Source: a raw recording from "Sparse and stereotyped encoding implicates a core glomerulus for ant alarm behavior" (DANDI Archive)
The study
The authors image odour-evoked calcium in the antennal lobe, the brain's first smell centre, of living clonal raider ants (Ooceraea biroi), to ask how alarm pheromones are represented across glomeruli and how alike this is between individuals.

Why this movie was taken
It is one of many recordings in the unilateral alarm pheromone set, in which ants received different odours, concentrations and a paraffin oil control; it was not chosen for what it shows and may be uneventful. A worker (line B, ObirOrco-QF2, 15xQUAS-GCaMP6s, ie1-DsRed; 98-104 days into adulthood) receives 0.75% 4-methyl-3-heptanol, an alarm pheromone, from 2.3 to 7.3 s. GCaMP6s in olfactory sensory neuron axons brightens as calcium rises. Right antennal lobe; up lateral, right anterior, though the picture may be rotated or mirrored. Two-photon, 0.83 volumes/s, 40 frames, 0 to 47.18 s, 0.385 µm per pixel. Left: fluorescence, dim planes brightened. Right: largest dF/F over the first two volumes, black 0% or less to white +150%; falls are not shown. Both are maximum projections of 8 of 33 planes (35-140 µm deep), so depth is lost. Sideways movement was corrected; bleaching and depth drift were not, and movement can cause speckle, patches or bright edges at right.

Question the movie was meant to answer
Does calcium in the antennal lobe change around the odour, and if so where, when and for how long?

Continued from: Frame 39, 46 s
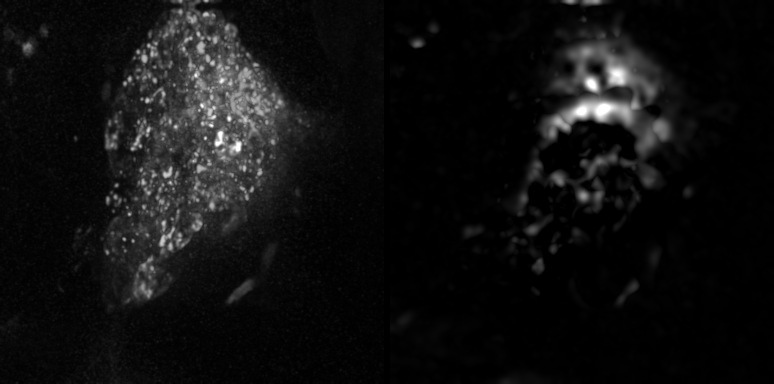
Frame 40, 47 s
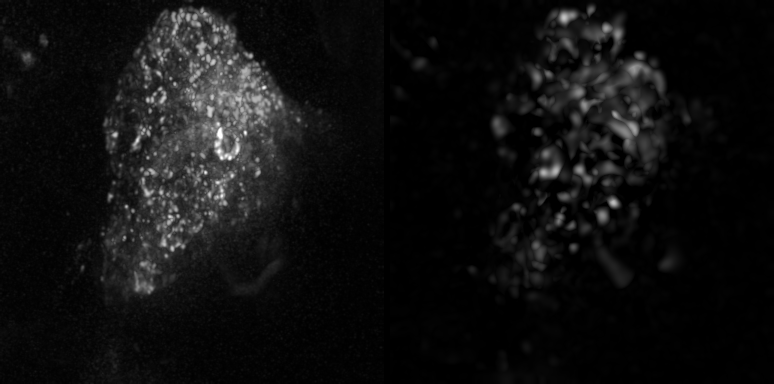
The brain probably swings back into its hooked pose at 47 s, and the recording ends, nearly 40 s after the odour, without a separable response in the sensory axons. The intense lateral arc collapses within one volume, too fast for typical GCaMP6s decay, as the central terminals close from blobs into a hook. The patchwork, the anterior streak, the anterior-lateral cap and the compact medial spot all return, and the strip at the field's lateral border vanishes. The posterior rise also reappears, again brightest along its medial edge, so it follows the pose like a displaced glomerular border.

Across the movie, no glomerulus fills evenly and stays raised around the pulse. The best-timed candidate is the anterior-rim strip, raised from 4 to 8 s, but it was also raised at 0 s and rose and fell with the posterior fibre; the medial patch at 6 s was briefer still. The site beside the hook stayed raised in most volumes from 11 s, through several poses, so a slow calcium change there is not excluded, though lasting displacement would do the same. None of this shows that the ant failed to detect 4-methyl-3-heptanol: a weak or brief input could be hidden by the movement or lie outside the planes shown.

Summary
Olfactory sensory neurons send axons into the antennal lobe, where in insects generally those sharing a receptor converge on one glomerulus. GCaMP6s in the axons reports calcium entering their terminals, the lobe's sensory input. Before the odour the terminals showed only weak, disorganised changes. During the 2.3 to 7.3 s pulse, a strip on the anterior rim rose at 4 s, peaked near 84% at 7 s and was gone by 10 s, and a small medial patch rose at 6 s and was nearly gone by 8 s. Both coincided with signs of a depth shift.

From 11 s the dominant event was probably brain movement. The central terminals switched between a hook and separate blobs, while a patchwork of rises appeared and vanished largely with these poses, though parts of the lobe also moved separately. Intense lateral arcs at 18, 24, 27 and 46 s shared one site, lacked matching arcs of GCaMP6s and came or went within single volumes, with the hook either broken or intact, so they were probably boundaries displaced in one or a few dim planes. Near the starting pose at 28, 40 and 42 s most of the lobe looked quiet, but an anterior site beside the hook stayed about 40% raised. I saw no separable calcium response in the axons.

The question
The movie answers only partly. No glomerulus filled evenly and stayed raised during or soon after the odour, which argues against a strong, lasting response in the planes shown. The anterior-rim strip, 4 to 8 s, has the right timing, but it was also raised at 0 s and followed a fibre outside the lobe, so movement is likelier and I cannot give a reliable place or duration. The anterior site beside the hook, raised in most volumes from 11 s to the end, began over 3 s after the odour ended, as the lobe shifted; slow calcium or lasting displacement would look alike. Few responding glomeruli would be expected: in this species alarm pheromones at 3 and 48% activate only a small fraction of about 500 (PMC11265976), and the dose here was 0.75%. A weak, brief or deeper response could be hidden, and one trial cannot show that the ant failed to detect the pheromone.

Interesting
1. The brain seems to revisit a few poses. The change between 0 and 1 s, before any odour, is nearly as large as the biggest later ones, so movement was not started by the odour. A lasting displacement does set in between about 10 and 21 s. Pumping, muscle activity or an alarm-related motor response could do this. I am fairly sure of the movement but not of any link to odour. Faster imaging with muscle recordings, compared with paraffin oil trials, would test it.

2. An arc at much the same site also came and went in another recording of this ant, given a different alarm pheromone. That fits a boundary fixed in this lobe better than a response to 4-methyl-3-heptanol. I am fairly sure of the recurrence but not of its cause; viewing each plane separately would show it.

3. The central hook is among the brightest structures throughout, and appears in that other recording too. Sensory axons may concentrate in the outer shell of one glomerulus, or the hook may hold high resting calcium or autofluorescent material. I am sure of the brightness but not its cause; a calcium-independent axonal label and unlabelled ants would separate these.

